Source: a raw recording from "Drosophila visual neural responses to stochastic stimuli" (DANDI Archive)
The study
The authors image neurons of the motion-detection circuit in the optic lobe of living fruit flies viewing visual stimuli. They alter ion channel expression in single cell types to ask how the timing of excitatory and inhibitory inputs to the direction-selective T4 and T5 cells relates to speed tuning.

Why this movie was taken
It is a control recording (female, Mi1_ArcLD, no manipulation listed); another fly in the collection expresses the sodium channel NaChBac in Mi1. Mi1 neurons, excitatory medulla inputs to T4, carry the voltage indicator ArcLight, which dims slightly on depolarisation. Two-photon, 930 nm; one greyscale fluorescence panel. The clip runs 0 to 59.69 s in 195 frames, each averaging 4 raw frames (about 0.31 s), using the stated 13 Hz; the series header says 3 Hz, taken to be an error. Stimulus content and times during the clip are not stored. Averaging hides fast signals, and voltage changes may be too small to see. Frames appear already motion-corrected, which can leave black margins and jumps; stripes or uniform flicker are probably stray stimulus light. Slight smoothing, fixed contrast, no bleaching correction; scale not recorded, orientation uncertain.

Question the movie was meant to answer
Does ArcLight fluorescence in control Mi1 neurons change during a session with visual stimuli, and if so, where and with what time course?

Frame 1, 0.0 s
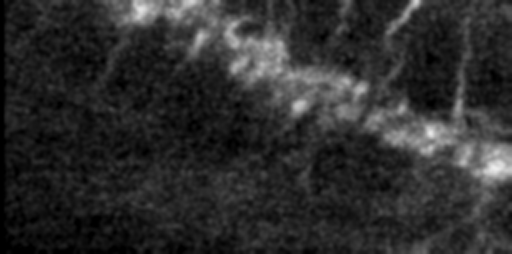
Mi1 neurons carry the brightness-increment (ON) signal through the medulla, roughly one cell per visual column, so neighbouring cells sample neighbouring points in space. From other work, photoreceptors drive L1, whose glutamate inhibits Mi1. When light increases, L1 hyperpolarises and releases less glutamate, so Mi1 depolarises and its acetylcholine excites T4 dendrites in layer M10. T4 compares this excitation with inhibitory inputs that differ in timing, so the speed of Mi1's voltage response helps set speed tuning. This control fly should show how unmanipulated Mi1 membranes behave, without the added NaChBac conductance.

Here ArcLight outlines Mi1 membrane in an oblique band of lumpy, partly merged arbors, with thin neurites running into it from one side and fainter ones on the other. The band is probably one of the layers where Mi1 branches (M1, M5 or M9–10); the neurites would be the axon shafts or cell-body fibres linking it to the rest of each cell. Brighter swellings, such as the one in the close-up, may be varicosities packed with membrane. Brightness differences between arbors mostly reflect membrane density, expression and focal plane, so a single frame cannot reveal voltage. It gives only a starting level, and depolarisation should later appear as slight dimming.

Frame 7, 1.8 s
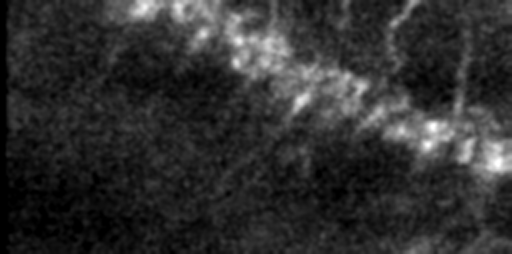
Mi1 arbors brighten together by about 17% over these 1.8 s, the direction ArcLight would take if the layer hyperpolarised, but tissue settling into focus explains it better. The branches sharpen by a similar proportion as they brighten, and the swelling at the bright end of the band gains less than the rest; the rise is also large for an indicator that typically changes by a few percent. That does not mean the cells are silent. In other work Mi1 responds to light with graded potentials lasting about a hundred milliseconds, so brief responses would largely average out within each 0.3 s frame.

Parts of the cells also come into focus separately. One neurite entering the band goes from broken segments to a more continuous, bent process, while a faint fibre becomes traceable from a bright swelling on the band's opposite edge. Neurites do not rearrange this fast, so small brain movements through the focal plane are the likely cause. The fibre suggests that this swelling lies where an Mi1 process leaves the layer, probably linking it to another arbor of the same cell.

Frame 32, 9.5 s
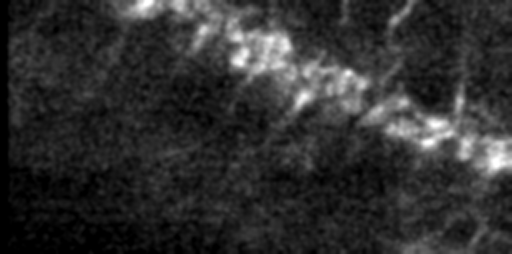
Mi1 arbors keep brightening together, by about a fifth from 1.8 s to a peak near 6.5 s, then ease back by some 7% by 9.5 s. A shared hyperpolarisation would raise ArcLight, but the beads and strands sharpen even more than they brighten, so the layer is probably still moving into focus. The small decline afterwards could be focus or slight bleaching. If the stimulus varies randomly across space, neighbouring columns could respond at different moments, leaving little shared dimming for these averaged frames to show.

The new evidence is anatomical. Several thin, roughly parallel fibres leave the band on the side opposite the thicker neurites, at intervals along it, as expected if each column contributes one Mi1 process. They come into view and fade separately; one below the bright end swelling is clearest at 5.5 s, then largely lost. Nearby, a clump resolves into two strands. Depolarisation would dim membrane without redrawing its outline, so shifts in focus are likelier.

Processes on both sides make the terminal M9–10 arbor less likely than I first allowed, and favour M1 or M5.

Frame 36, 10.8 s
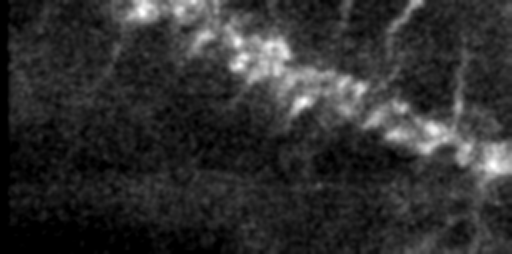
Mi1 membranes again show no sustained voltage change across the layer. The one local candidate is an arbor near the middle of the band: its bright spots and a short spur on its edge soften into a diffuse patch by 10.2 s, partly sharpen at 10.5 s, then blur again. Depolarisation should dim ArcLight by a few percent without erasing the spur or smearing the branches, and the swelling beside this arbor stays bright throughout. A small focal shift therefore explains the change better, although a weak response hidden beneath it cannot be excluded.

The fine processes fit this reading. By 10.8 s the bent neurite can be followed closer to the band, and the fibre below the bright end swelling, largely lost earlier, is visible again, while a faint patch beyond the middle of the band has faded. The returning fibre supports a stable Mi1 process drifting through focus, rather than one that retracted and regrew.

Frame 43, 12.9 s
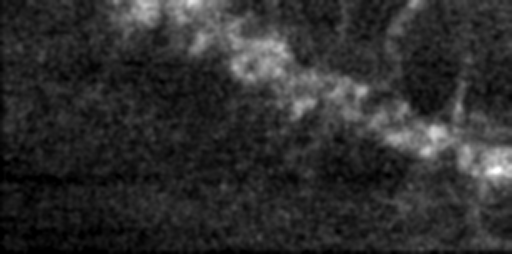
Mi1 arbors dim together for the first time at 12.9 s, the direction a shared depolarisation would give, but movement of the brain is the likelier cause. The layer loses more than a quarter of its signal within about a second, far more than the few percent ArcLight typically gives. The loss also comes with changes voltage cannot make: bright spots within the arbors smear, fibres leaving the far side of the band largely disappear, and the bent neurite turns fainter and broader while its lower course shifts. The dark motion-correction margin also changes in this frame, which fits a tissue jump. A small voltage response could still lie beneath it; recovery of both sharpness and brightness would support movement.

Before this, the layer held its level through 12.3 s and slipped by about a tenth at 12.6 s, with the mid-band arbors weakening most. At 11.4 s the mid-band swelling tapered into a long, thin fibre, with others running roughly parallel from neighbouring arbors, strengthening the case for repeated columnar Mi1 processes continuing beyond this layer.

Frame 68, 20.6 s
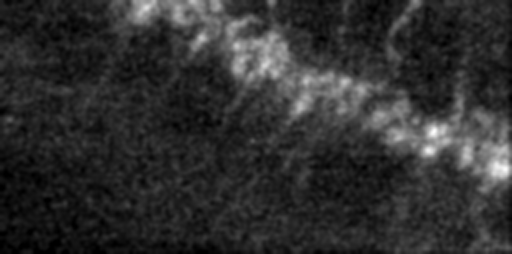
Mi1 membranes partly recover from the shared dimming, and the way they do so supports brain movement over a layer-wide depolarisation. The loss is deepest at 13.5–14.5 s, about 40% below the level before it, when arbors along the whole band blur and their bright spots merge. By 16.6 s the arbors have regained most of the lost signal and are more finely structured again, and the straight neurite entering the layer shows a distinct bead. Sharpness and brightness return together, as expected when tissue moves back towards focus; repolarisation alone would restore brightness without sharpening the branches. A second, shallower dip follows at 17.2–17.5 s, again with softening and a shift of the motion-correction margin.

The processes then vary independently. At 16.6 s the bent neurite's outer segment is bright but its lower bend is lost, while a fibre leaves the far end of the band. By 20.6 s that bend has returned, the straight neurite has faded and fibres trail from the mid-band arbors instead. Neighbouring processes probably cross the focal plane at different depths. The layer ends about a sixth below its 10.8 s level and still softer, so focus alone could account for the difference; bleaching cannot be judged here, and small or brief Mi1 responses could still be hidden.

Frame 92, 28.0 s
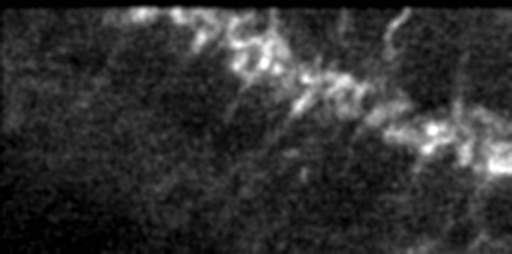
Mi1 arbors brighten together at 28.0 s, the direction ArcLight would take if the layer hyperpolarised, but a return to sharper focus explains it better. The signal climbs by about 45% from 25.5 s, far beyond ArcLight's usual range, as diffuse arbors resolve into distinct strands and beads. The straight neurite near the band's bright end, clear at 21.8 and 26.8 s, becomes fainter meanwhile. A shared voltage change should not sharpen some parts of the cells while another part fades, and a motion-correction margin appears as the layer brightens. Before this, the layer dipped twice by about a sixth, at 22.8 s and 25.2–25.5 s, softening each time.

The sharper view supports the columnar layout: roughly parallel fibres now leave several arbors at once, and the mid-band swelling continues inward as a strand and outward as a fibre, so it is probably part of a through-going Mi1 process. Beaded strands surround dark gaps, which probably hold unlabelled partners or neighbours in each column. The layer is again as bright as at 9.5 s, so bleaching has been slight, although changing focus limits that comparison.

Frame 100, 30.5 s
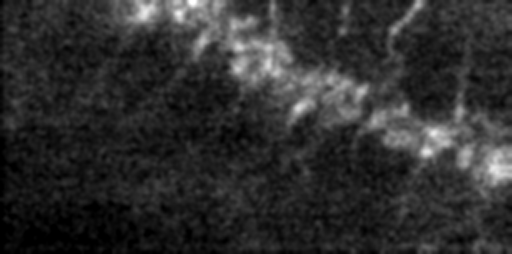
Mi1 arbors dim after 28.3 s, the direction of a shared depolarisation, but tissue moving through focus again fits better. The layer drops at 28.9 s, holds until 30.2 s, then drops again to end about a quarter lower. The paired swellings and end swelling near the band's bright end are strongest at 28.0–28.3 s and lose their intense cores by 30.5 s. Meanwhile the straight neurite beside them becomes clearer, best at 29.2–29.5 s, and the bent neurite and a short fibre beside it sharpen by 30.5 s. Depolarisation would not be expected to brighten some parts of these cells, although a small response could be hidden.

Fibres on the opposite side mostly go the other way: several are traceable at 28.9 s, and few remain by 30.5 s. The processes entering and leaving the layer therefore probably lie at different depths, as if the columns are tilted relative to the imaging plane. At 29.5 s the straight neurite appears to curve into the paired swellings, suggesting that it supplies this arbor, though overlap of neighbouring cells could look the same.

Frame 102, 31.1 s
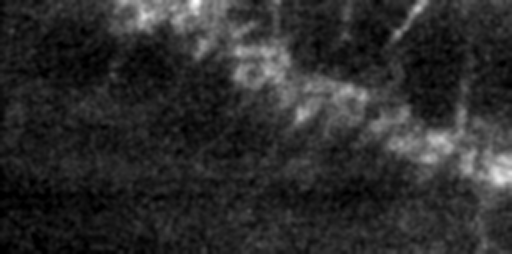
Mi1 arbors dim and soften along nearly the whole band over these 0.6 s, losing about a sixth of their signal; only the swelling at the bright end largely holds its level. A shared depolarisation would act in this direction, but movement through focus explains it better, because the tissue also jumps along the entering neurites by 31.1 s, the largest displacement of the session so far. The mid-band swelling and the bright spots beside it lose contrast as their outlines change. The bent neurite loses its lower bend by 31.1 s while its outer segment stays bright, and the straight neurite becomes broader and fainter. Voltage would not redraw processes this way, though a small local response could be hidden.

On the opposite side, the fibre seen at 30.5 s beside the mid-band arbors fades by 30.8 s. By 31.1 s a different short fibre hangs from a neighbouring arbor, and another is traceable below the bright end swelling. This exchange further supports neighbouring Mi1 processes lying at different depths, rather than growing or retracting.

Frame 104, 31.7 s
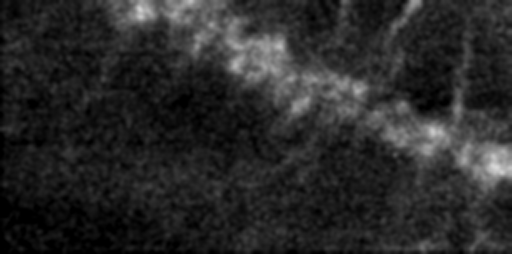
Mi1 arbors stay at the dimmed level reached at 31.1 s, with no further layer-wide change that could suggest a continuing depolarisation. Only the paired swellings lose a little more ArcLight signal, and shifting focus explains that better. The end swelling's intense core weakens by 31.4 s and its edges soften by 31.7 s, while an arbor further along turns from a ring around a dark gap into a filled patch. Over the same 0.6 s the straight neurite becomes much brighter and traceable over a longer stretch, and the bent neurite's outer segment fades at 31.4 s before returning with its lower bend. The whole layer also shifts back along these neurites, so the membrane is being sampled at a new position and depth.

On the far side, a fibre tapers from the end swelling at 31.4 s and is mostly lost by 31.7 s, when a faint one hangs from the paired swellings instead. Small bright spots now reach the field's edge beyond these fibres; they may belong to the next layer where Mi1 branches, although an edge effect of motion correction is possible.

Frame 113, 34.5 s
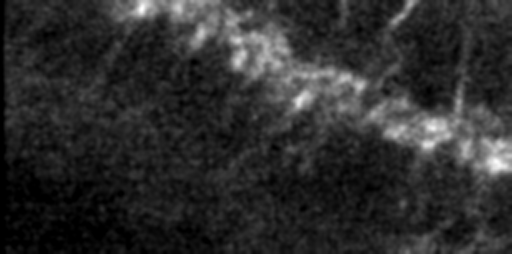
Mi1 arbors stay soft and dim until about 33.2 s, then brighten by nearly a quarter and regain compact cores by 34.5 s. A shared hyperpolarisation would also raise ArcLight, but focus explains this better: diffuse patches resolve into separate spots and strands, most clearly in the paired swellings, end swelling and mid-band swelling. A few-percent voltage signal could lie beneath this without being separable.

The returning focus links processes to the layer more firmly. The bent neurite, only an outer segment at 33.2 s, can be followed at 34.5 s through its zigzag almost to the band. The straight neurite repeatedly reaches the edge of the paired swellings, strengthening the idea that it supplies that arbor. On the far side, fibres again take turns, one beside the far-end arbor at 32.6 and 34.5 s and another from its neighbour at 33.8 s.

The spots at the field's edge return as a broader patch extending into the tissue, so they are probably labelled membrane rather than a correction artefact. Another Mi1 layer is one candidate; the outlines of labelled cell bodies are another.

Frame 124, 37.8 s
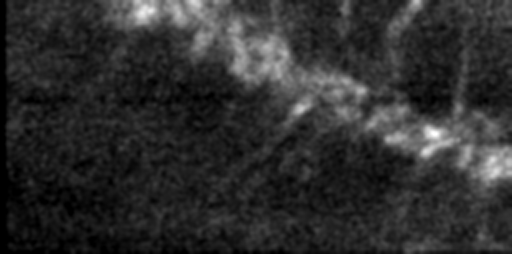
Mi1 arbors still show no convincing voltage change: they sharpen and brighten to 36.3 s, then soften and lose about a quarter of their signal by 37.8 s. Shared hyper- and depolarisation could change brightness in this order, but they would not resolve and then blur individual branches, so brain movement through focus remains the better explanation. At 37.8 s the end swelling has lost its compact core while the neighbouring paired swellings are crisp, as expected if they lie at different depths.

That focus clarifies how the cells are built. The lower paired swelling resolves into an elongated strand running toward the base of the straight neurite; at 36.3 s the two nearly meet, strengthening the case that this neurite supplies the arbor, though the join itself is not resolved. The mid-band swelling tapers into a long, straight fibre at 36.6 and 37.8 s, further evidence of an Mi1 process continuing beyond this layer. Meanwhile the bent neurite's lower zigzag drops out of view.

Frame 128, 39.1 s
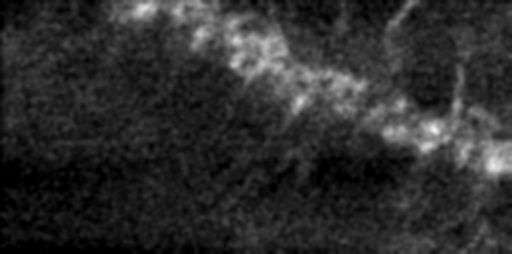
Mi1 arbors again show no convincing voltage change. The paired swellings dim and merge at 38.2 s, the direction of a local depolarisation, but they regain separate outlines by 38.5 s and crisp ones by 38.8 s, so a brief excursion through focus fits better. The end swelling recovers its compact core at 38.5 s, before its neighbours are sharpest, again suggesting that they lie at different depths.

The useful result is a fuller view of one possible Mi1 process. At 38.8 s the lower paired swelling sends an arched strand toward the base of the straight neurite, while a faint fibre leaves its other side. This swelling may therefore sit on a process that passes through the layer, as suggested for the mid-band swelling. At 39.1 s the strand breaks into beads, but the straight neurite brightens and can be followed into the band's edge. The actual join remains unresolved, so overlapping neighbours are still possible. The mid-band fibre, long at 37.8 s, is reduced to a short taper.

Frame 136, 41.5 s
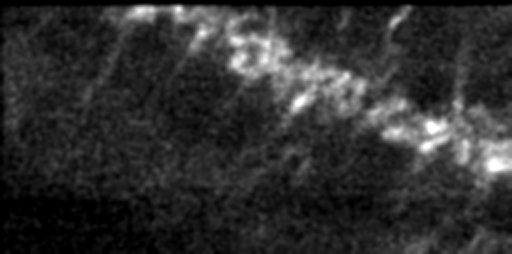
Mi1 arbors brighten together by about 30% between 39.1 and 41.5 s, the direction ArcLight would take with a shared hyperpolarisation, but return to focus remains the better explanation. The mid-band, paired and end swellings gain compact cores as the branches between them sharpen, while the straight neurite does not brighten with them and, if anything, fades along its outer length; a motion-correction margin has also appeared since 40.3 s.

This focal plane gives one of the clearest views of columnar repetition. At 40.6 s roughly parallel fibres leave several neighbouring arbors; the mid-band fibre is longest at 41.2 s, and the two nearest the band's far end remain traceable well beyond the layer at 41.5 s. Each probably belongs to a different Mi1 cell.

At 41.5 s the straight neurite ends in a bead roughly in line with a short strand between the paired and end swellings. My earlier link to the paired swellings is therefore less certain: it may instead pass through the layer via this strand, or branch to both.

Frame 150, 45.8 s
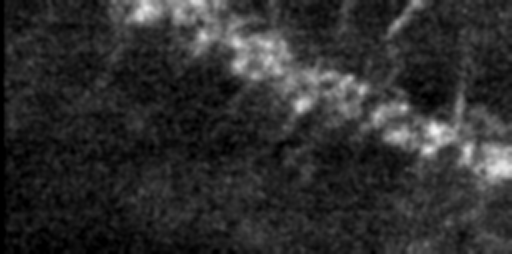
Mi1 arbors hold their ArcLight level until about 44.5 s, then dim by about a sixth by 45.8 s. A shared depolarisation would act in this direction, but brain movement fits better. The paired, end and mid-band swellings lose their compact cores and fibres on the far side mostly fade, while the straight neurite keeps roughly its level and the bent neurite's outer segment becomes crisper by 45.8 s. The motion-correction margin also changes. As near 30 s, the entering processes do not follow the layer and the leaving fibres, which supports a columnar axis tilted through the imaging plane. A response of a few percent could still be hidden.

At 43.1 s the mid-band fibre and its neighbour run in parallel, then fade. Thin strands near the field's edge at 43.7 s branch and partly enclose a dark space. They could belong to another Mi1 layer, but a labelled membrane around an unlabelled interior is also what a cell body would look like. The straight neurite's base now slants toward the paired swellings at 43.7 and 45.8 s, swinging the evidence back toward that arbor, although the short strand beyond remains a possible continuation.

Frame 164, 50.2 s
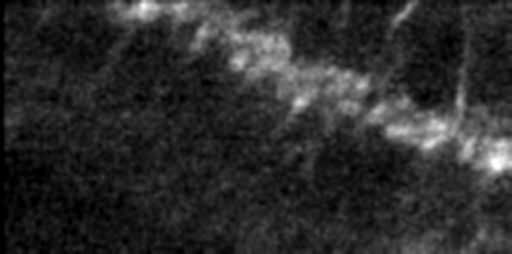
Mi1 arbors dim along the whole layer and then recover, the sequence a shared depolarisation and repolarisation would produce, but an excursion through focus again explains it better. The loss builds from about 46.5 s and is deepest at 48.0–48.6 s, a quarter below the 45.8 s level, when the paired and end swellings blur into diffuse patches. Their cores and strands then return together by 49.5–50.2 s. The straight neurite stays traceable throughout and does not dim with the layer. If it belongs to one of these arbors, a depolarisation strong enough to cause this loss should probably have dimmed it too. The drop also looks much larger than ArcLight's usual few percent. Recovery to near the 45.8 s level again argues against strong bleaching.

At 50.2 s the straight neurite's base again slants into the paired swellings, now resolved as elongated strands, modestly favouring that arbor as its target. The mid-band fibre and one near the band's far end also return, consistent with stable columnar processes re-entering focus.

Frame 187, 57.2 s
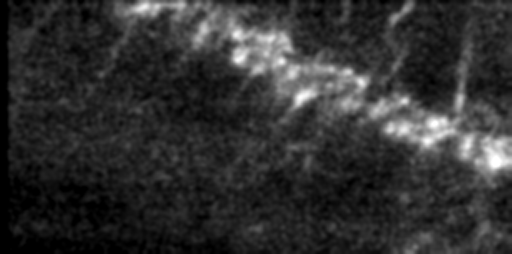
Mi1 arbors show no convincing voltage change across these 7 s. They start soft, brighten slightly to 51.4 s, and gain about a sixth more by 52.6 s as crisp beads appear. This is the direction of a shared hyperpolarisation, but branches resolving from haze again point to focus. They then stay near that level through 57.2 s. Nearly a minute in, sharp frames remain about as bright as before, so bleaching is still slight and no slow drift in Mi1 voltage is evident, though changes of a few percent could be missed.

The straight neurite also comes into better focus, brightening by about 40% to become one of the clearest processes by 57.2 s. The steadier view strengthens the case for a through-going process at the mid-band swelling. Its outward fibre is longest at 52.6 s, shortens, and partly returns at 57.2 s. At 54.8 s a faint strand runs from the swelling obliquely across the arbor toward the opposite edge, where a short spur appears at 57.2 s, probably the same Mi1 process entering. The bent neurite's lower part can be followed almost to the band from 53.5 s, aiming between two neighbouring arbors, so its target remains unresolved.

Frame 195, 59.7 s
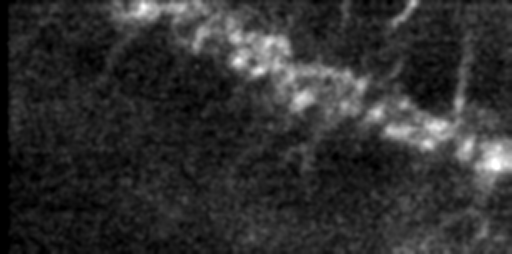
Mi1 arbors end the session with no convincing voltage change. The layer holds its ArcLight level within a few percent until 58.2 s, then eases, ending about 15% below its 57.2 s level; roughly half of that falls in the last frame, with slight softening, and it is smaller than most earlier excursions through focus. Over the minute, bleaching was slight and the large dimmings came with blurred branches. This does not show that Mi1 was silent, because graded responses of a few percent would need the raw frames aligned to stimulus times.

The last frames clarify the wiring instead. The straight neurite's base hooks into the paired swellings at 57.5 s and again at 59.4 s, making that arbor its likeliest target, though an overlapping neighbour remains possible. A beaded fibre below the end swelling approaches the strands near the field's edge at 57.5 s, and by 59.7 s the swelling tapers toward a loop there. An Mi1 process may link the layer to another arbor, or to a cell body outlined by labelled membrane; the loop alone cannot tell. The mid-band swelling's fibre has dropped out of view, while a neighbour's branching process returns.

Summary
Mi1 neurons relay brightness-increment signals through the medulla, roughly one cell per visual column. From other work, light relieves L1's glutamatergic input to Mi1 dendrites in M1 and M5 (PMC6845231), so Mi1 depolarises and excites T4; the timing of that response helps set speed tuning. Here Mi1 membranes form a layer of beaded arbors, with thicker neurites on one side and finer, roughly parallel fibres on the other.

Over the minute these arbors kept their arrangement and showed no convincing voltage change, although ArcLight signal varied from about two thirds to 1.25 times its mean. The layer brightened by some 40% over the first 6 s, dimmed to its lowest at 13.5–14.5 s, 31–33 s and 48.0–48.6 s, dipped more briefly at 17, 23, 25 and 38 s, and regained brightness at 28.0, 36.3, 41.5 and after 52.6 s. Brightness rose and fell almost exactly with branch sharpness, while individual neurites came and went separately, so brain movement through focus explains these episodes best. Fibres that vanished later returned, as stable processes would. The sharpest frames late in the session were within about 5% of the sharpest early ones, so bleaching was slight and no large, slow voltage drift was evident.

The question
The movie answers partly. ArcLight fluorescence does change, mostly across the whole layer, over roughly 0.3 s to several seconds, but none of it can be assigned to Mi1 voltage. A pure dimming would leave the arbors' relative contrast unchanged; in the three deepest losses it fell by 11–15%. At 48.0–48.6 s the layer was down by a quarter or more while the straight neurite kept its signal, which a shared depolarisation would not produce. Once sharpness is accounted for, frame-to-frame scatter of about 4% remains, so responses of a few percent, around a hundred milliseconds long, or staggered between columns could all be hidden. Three other control flies varied less (standard deviation 2–6% against 14% here), so this recording is unusually limited by movement. Raw frames aligned to the stimulus, with focus monitored, are needed.

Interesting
Mi1 processes appear on both sides of this layer, which argues against the terminal M9–10 arbor. In another control fly three Mi1 layers are visible, and the middle one has stout parallel processes on one side and finer ones on the other, as here. M5 is therefore the likeliest identity, with M1 possible. I am moderately confident. A z-stack with a neuropil counterstain and sparsely labelled Mi1 cells would test it.

Labelled strands near the field's edge include a closed ring that stays in the same place all session (clear at 43.7 and 59.7 s). It could be part of the next Mi1 layer or the membrane of a cell body; a cell body would favour M1 for the main layer, because Mi1 somata lie outside it. Following the fibre below the end swelling through a z-stack would decide.

Mi1 strands within the layer surround dark gaps, clearest at 41.5 and 59.7 s. The gaps may hold unlabelled columnar partners, such as L1 terminals, marking where Mi1 receives input. The gaps recur, but their contents are a guess. Labelling L1 in a second channel, or comparing with electron-microscopy reconstructions, would test this.

Compact bright swellings persist at the same places, notably mid-band and at the band's bright end. They may be varicosities rich in surface membrane, or internal ArcLight pools that would not report surface voltage and would dilute the signal. I cannot tell which. Synaptic and plasma-membrane markers, plus stimulus-locked responses compared between swellings and thin branches, could distinguish them.

